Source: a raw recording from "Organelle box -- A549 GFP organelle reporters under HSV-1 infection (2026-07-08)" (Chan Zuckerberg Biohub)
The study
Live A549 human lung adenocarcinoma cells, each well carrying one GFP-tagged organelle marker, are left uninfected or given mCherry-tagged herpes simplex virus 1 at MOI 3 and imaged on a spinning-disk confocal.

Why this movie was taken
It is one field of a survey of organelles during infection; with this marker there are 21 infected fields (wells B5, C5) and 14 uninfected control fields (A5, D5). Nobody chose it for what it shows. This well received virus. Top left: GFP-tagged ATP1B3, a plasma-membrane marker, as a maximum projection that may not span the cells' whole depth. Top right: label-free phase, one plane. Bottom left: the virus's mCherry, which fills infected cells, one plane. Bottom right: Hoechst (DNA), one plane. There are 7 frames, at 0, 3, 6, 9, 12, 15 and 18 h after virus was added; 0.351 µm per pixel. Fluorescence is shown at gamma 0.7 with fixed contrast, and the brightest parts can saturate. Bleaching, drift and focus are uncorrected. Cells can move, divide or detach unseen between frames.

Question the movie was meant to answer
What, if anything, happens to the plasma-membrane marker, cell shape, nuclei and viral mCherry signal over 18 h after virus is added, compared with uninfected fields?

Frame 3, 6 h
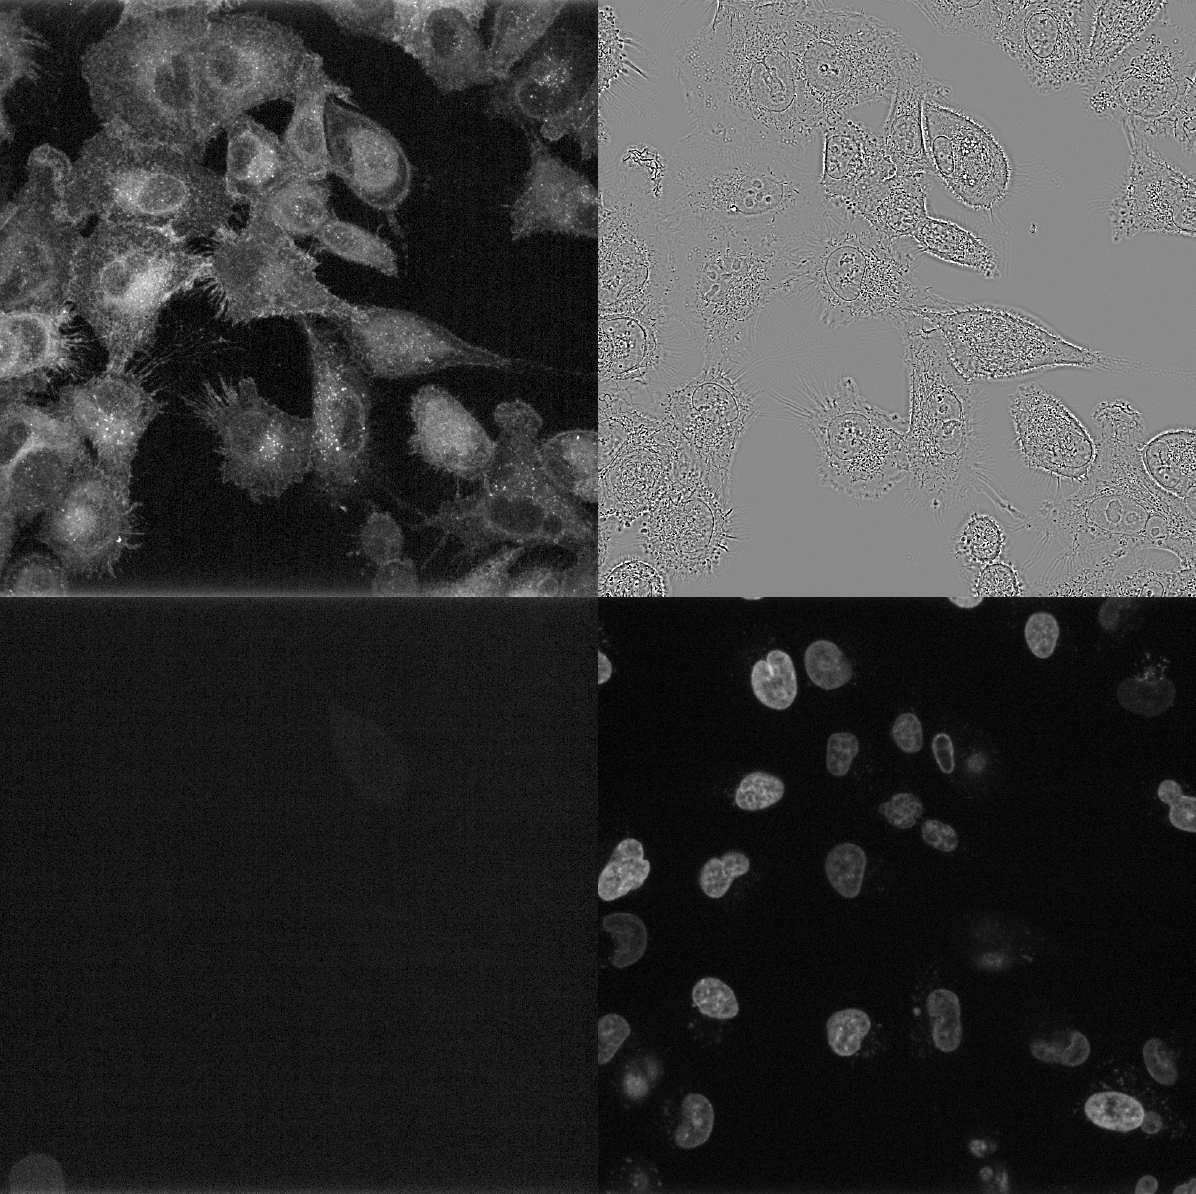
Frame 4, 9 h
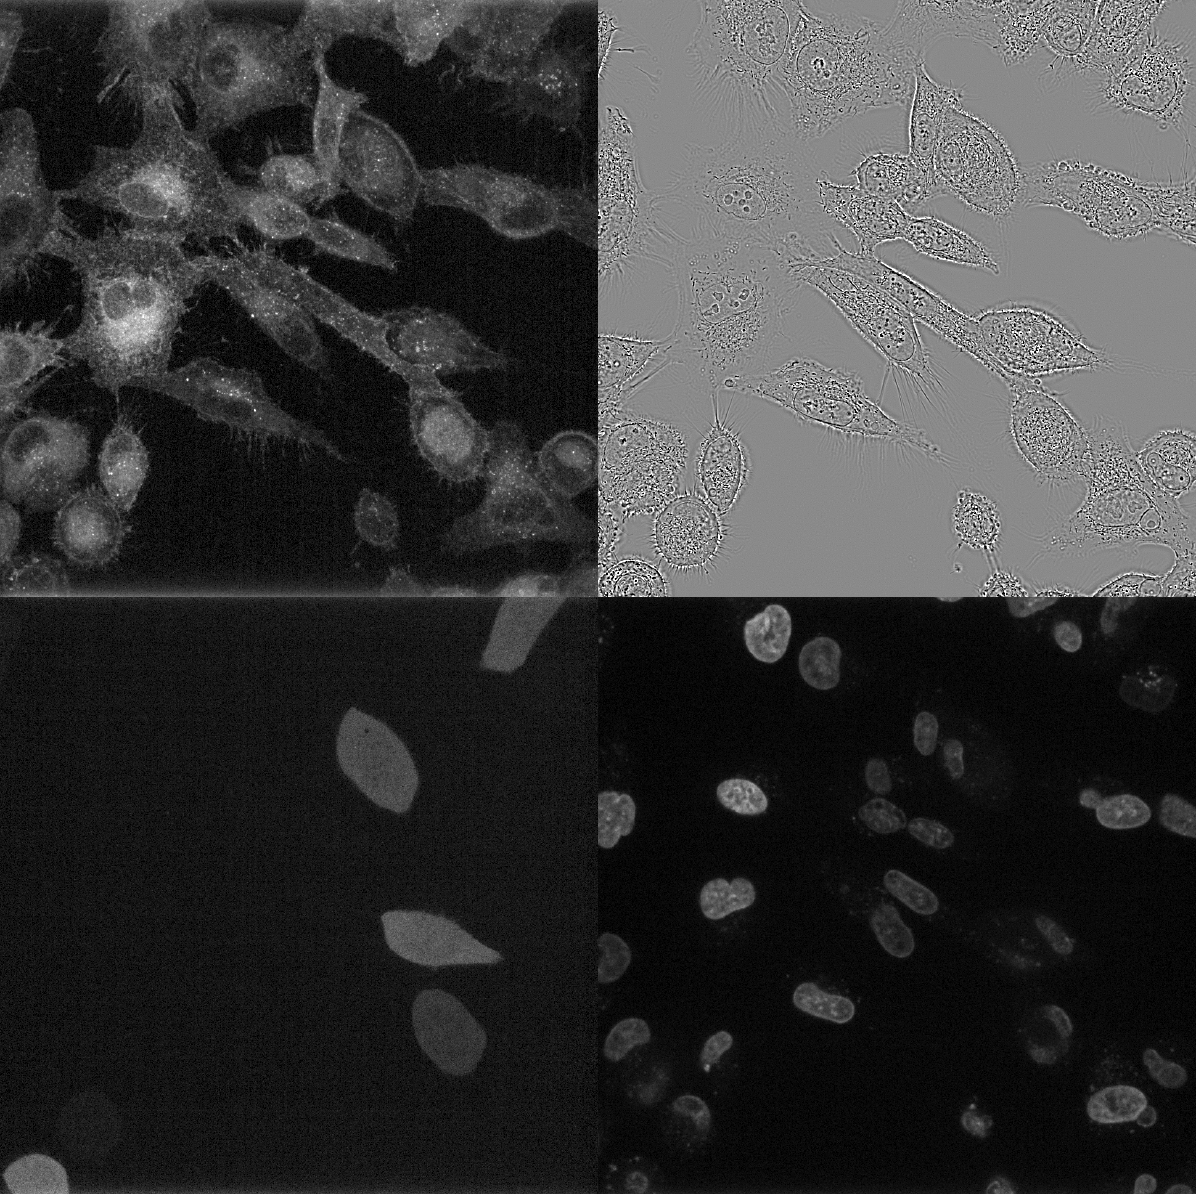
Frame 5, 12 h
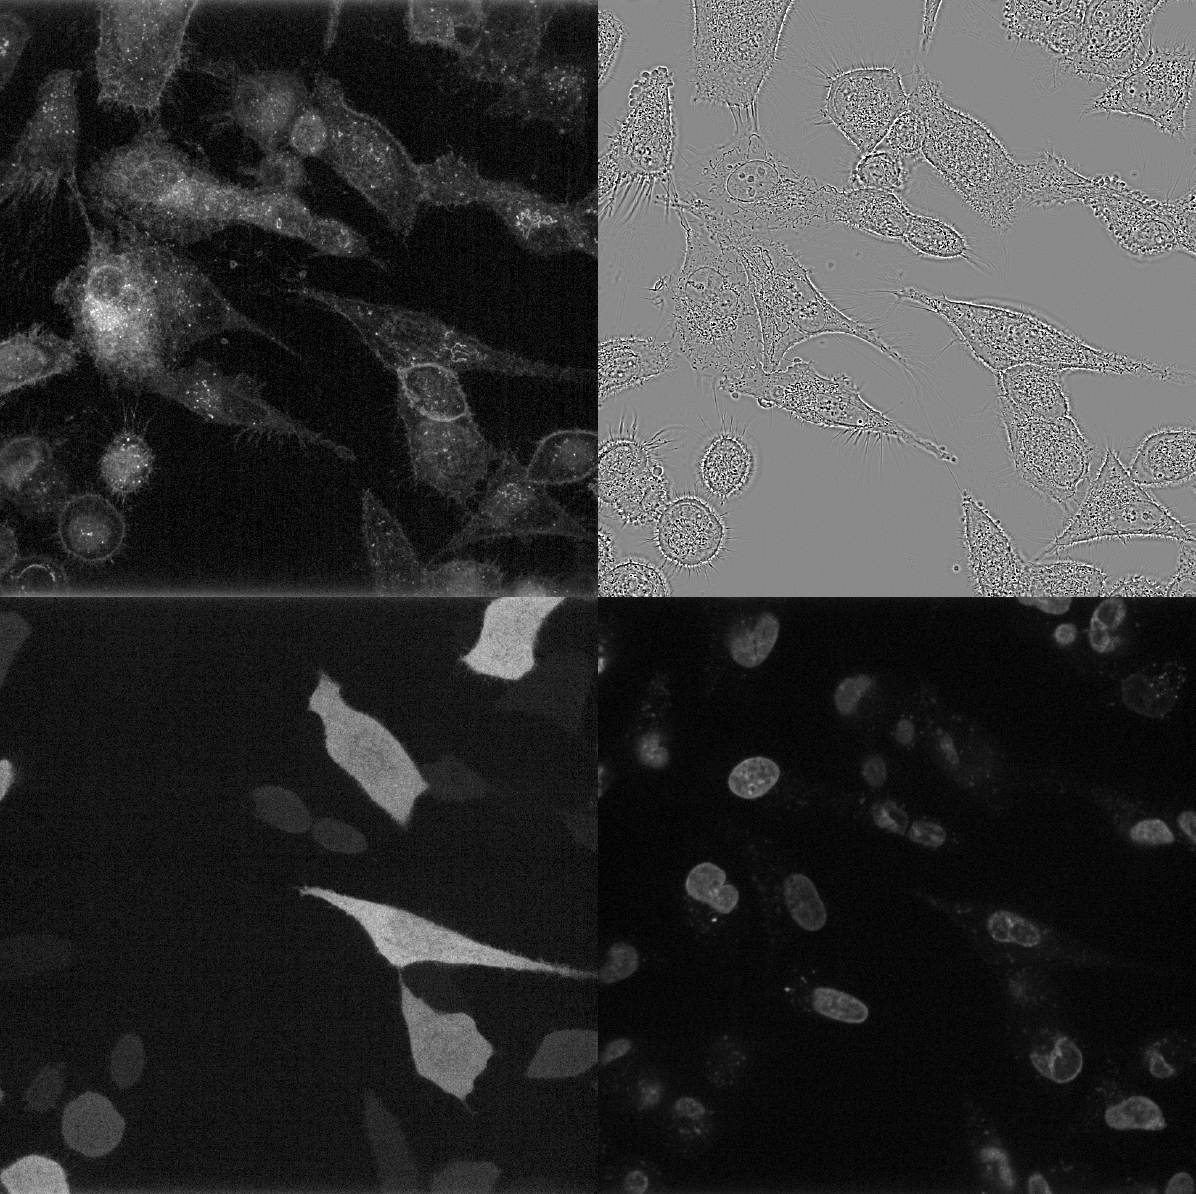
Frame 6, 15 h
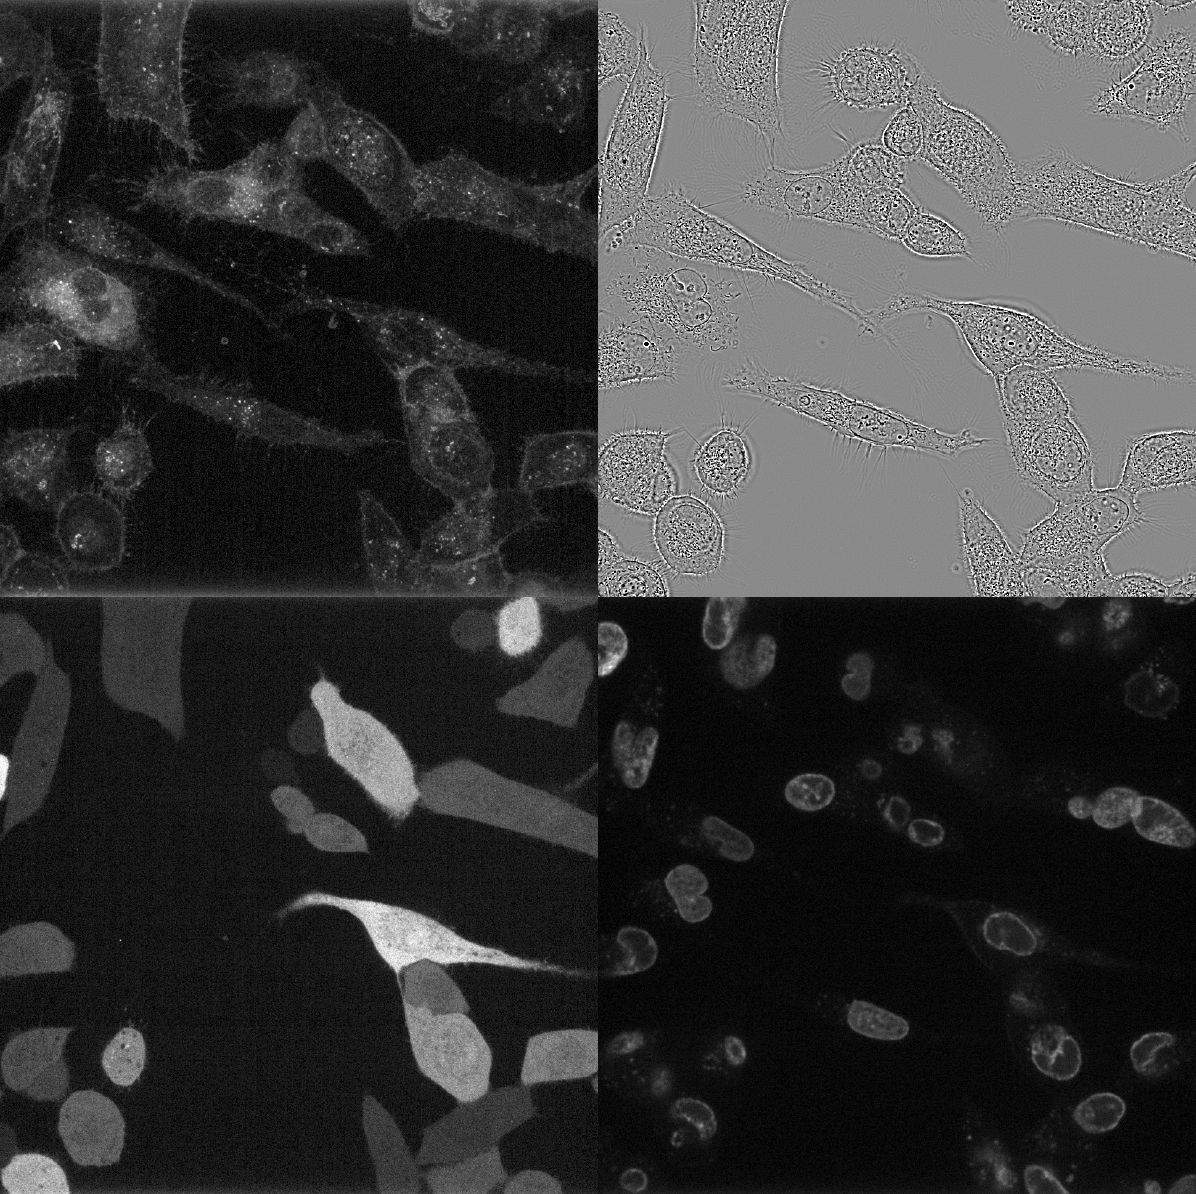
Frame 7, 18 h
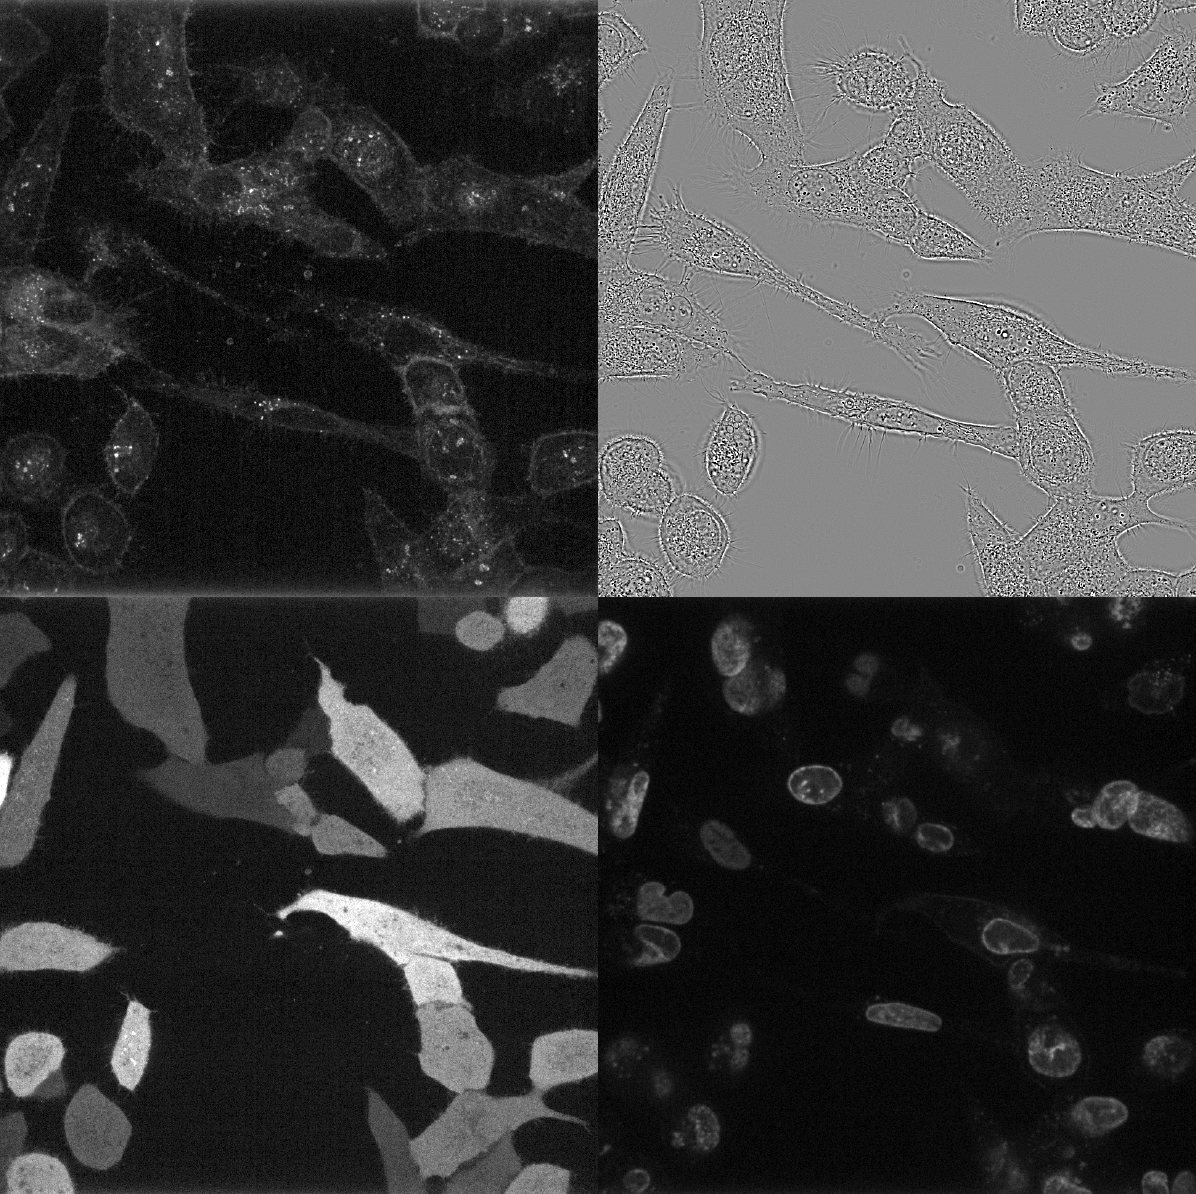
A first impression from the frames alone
Small ATP1B3-positive rings remain on vacated substrate. From 12 h the gap holds tiny ring-like ATP1B3 objects with no cell body around them. At least one seems to keep nearly the same place at 12 and 15 h, and probably at 18 h. Retracting cells left ATP1B3-positive fibres here from 6 h, so these could be migrasome-like vesicles or fibre remnants that swelled after breaking. Migrasomes form on retraction fibres in other migrating cells. Shedding of surface membrane could account for a little of the ATP1B3 lost from cells, and such vesicles might carry viral material. Infected cells could also be blebbing, or out-of-focus debris could look ring-like. The notes do not describe these objects.

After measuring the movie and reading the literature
Retracting infected cells leave membrane bubbles behind
As herpes-infected lung cells pull back, a few tiny hollow membrane bubbles stay stuck to the dish where cells or their tethers had been, much like known trail vesicles called migrasomes, but the uninfected fields leave too little bare ground to tell whether the virus matters.

What could not be tested comes first. Uninfected cells here spread until nearly confluent and vacate at most 0.02 x 10^4 um2 per frame, against about 1-1.5 in infected fields at 18 h. So zero rings in two usable controls does not show that infection is needed. Nor is there a migrasome, cell-death or virion stain.

What is seen is a small number of hollow bodies on ground that retracting cells left. Four objects in this field pass a ring-versus-disc test, 2 of 42, 2 of 42 and 2 of 60 background spots at 12, 15 and 18 h; random background passes 0 of 280. Shells are 1.4-2.0 um across. Only A is a ring in more than one frame; B and C pass once each and the fourth is weak. A, B and C also appear in label-free phase. Maximum projection and resizing treat all spots alike, and nearly all the others are not rings, so processing is an unlikely source.

A, B and C stay put. From 15 to 18 h they shift together by about 5 px, and the background spots vote for the same shift: stage drift.

One origin is visible. A is a triangular node on retraction fibres at 6 and 9 h and a ring from 12 h. Migrasomes are known to grow over hours at fibre junctions to about 2 um. B and C were not traced to fibres, so vesicles from dying-cell footprints, known in influenza-infected A549, or settled blebs remain possible for them.

Repeats are thin. B5_11 gives one ring in one frame, though its spots persist well; C5_4 gives one borderline ring and weak persistence. All six ring objects lie on vacated ground.

Three of four tracked vesicles show the viral reporter, each in one frame: A at 15 h, B and C at 18 h. GFP bleed-through is not seen. Late filling would be new, but A loses the signal by 18 h, co-detection at 18 h is only 3 of 60, 4 of 39 and 0 of 37 spots in the three infected fields, and phase profiles change too. With a single mCherry plane, focus cannot be excluded, and virions are not shown.

The record reports none of this. Nearest opened paper: PMC12510583, on virus-induced migrasomes including HSV-2. In ten searches I found none for HSV-1 in A549 with this marker; the primary HSV-2 paper could not be read. This is a modest new case of a known kind.

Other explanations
1) Vesicles from footprints of dying cells (FOOD/F-ApoEV, about 2 um, in influenza-infected A549; PMC12528690): about 15%. For: same size, same line, substrate-bound remnants that round up; infected cells here retract. Against, for A only: its fibre node was present by 6 h with cells still spread nearby. No death marker, so untested.
2) Blebs or fragments that settled: about 7%. For: B and C have no traced fibre origin, and (330,324) is seen once beside a cell. Against: fixed positions of A-C, vacated ground.
3) Defocus, noise or processing: under 2%. Maximum projection would keep the in-focus plane and so favours a filled spot over a defocus ring; resizing could add edge ringing, but most spots, including C at 15 h, went through the same processing and are not rings; random background gives 0 of 280; phase is independent.
4) Floating debris: about 1%. Loose clumps in control A5_8 change place between frames.
For mCherry, no option is favoured strongly: (a) present earlier but outside the one plane or below detection, about 55%; (b) late filling through a tether, about 20% (B has fibres toward a bright cell in phase); (c) attached red particle or autofluorescence, about 25%. Phase profiles change when mCherry does: A's dark centre fades from 127 to 134 between 15 and 18 h, and B's centre goes from 107 to 143. That fits a focus change but also a change in the vesicle.

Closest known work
NEAREST OPENED: PMC12510583 (passages), review of virus-induced migrasomes in cells infected with SARS-CoV-2, chikungunya, vaccinia and HSV-2; HSV-2 virions in migrasomes isolated from infected HaCaT cells. Same: herpesvirus infection, migrasome-like vesicles. Differs: HSV-2, HaCaT, isolated vesicles; the passages returned name no HSV-1, A549 or ATP1B3. What is left as new here is small: a live series in HSV-1-infected A549 with ATP1B3, with one vesicle followed from node to ring.
PMC10436035 (Liu et al. 2023, primary HSV-2 paper): tried, not in the open collection; known only through PMC12510583 and PMC11473597.
PMC11473597 (opened, passages): migrasome review; same size, junction origin, hours-long growth; mentions HSV-2.
PMC12528690 (opened, passages): footprint of death; A549, viral infection, about 2 um substrate-bound vesicles; differs in apoptosis and influenza A.
PMC5674152 (not opened; search text): vesicles on fibre tips/intersections detach after fibres break.
PMC5923088 (not opened; search text): HSV-1 microvesicles in oligodendrocytic cells.

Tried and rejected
Phase-texture drift: inconsistent vectors, replaced by a vote over background spots; that vote is clear in B5_8 for 15 to 18 h and in B5_11, but not in C5_4 (2-3 votes). A first drift script failed on a library argument. GFP bleed-through tested at 0 h and not found. Raw mCherry spot counts on vacated ground at 18 h (35, 14, 27) mostly sit near mCherry-bright cell edges; away from them 8, 1 and 6 remain, so no general claim of red vesicles is made. Ring detection over all spots in five movies cut the claim down to 4 objects here, 1 in B5_11 and 1 borderline in C5_4. Infected-versus-control density comparison rejected for want of vacated ground. A5_1 rejected as unusable. Phase profile as a focus test was inconclusive.

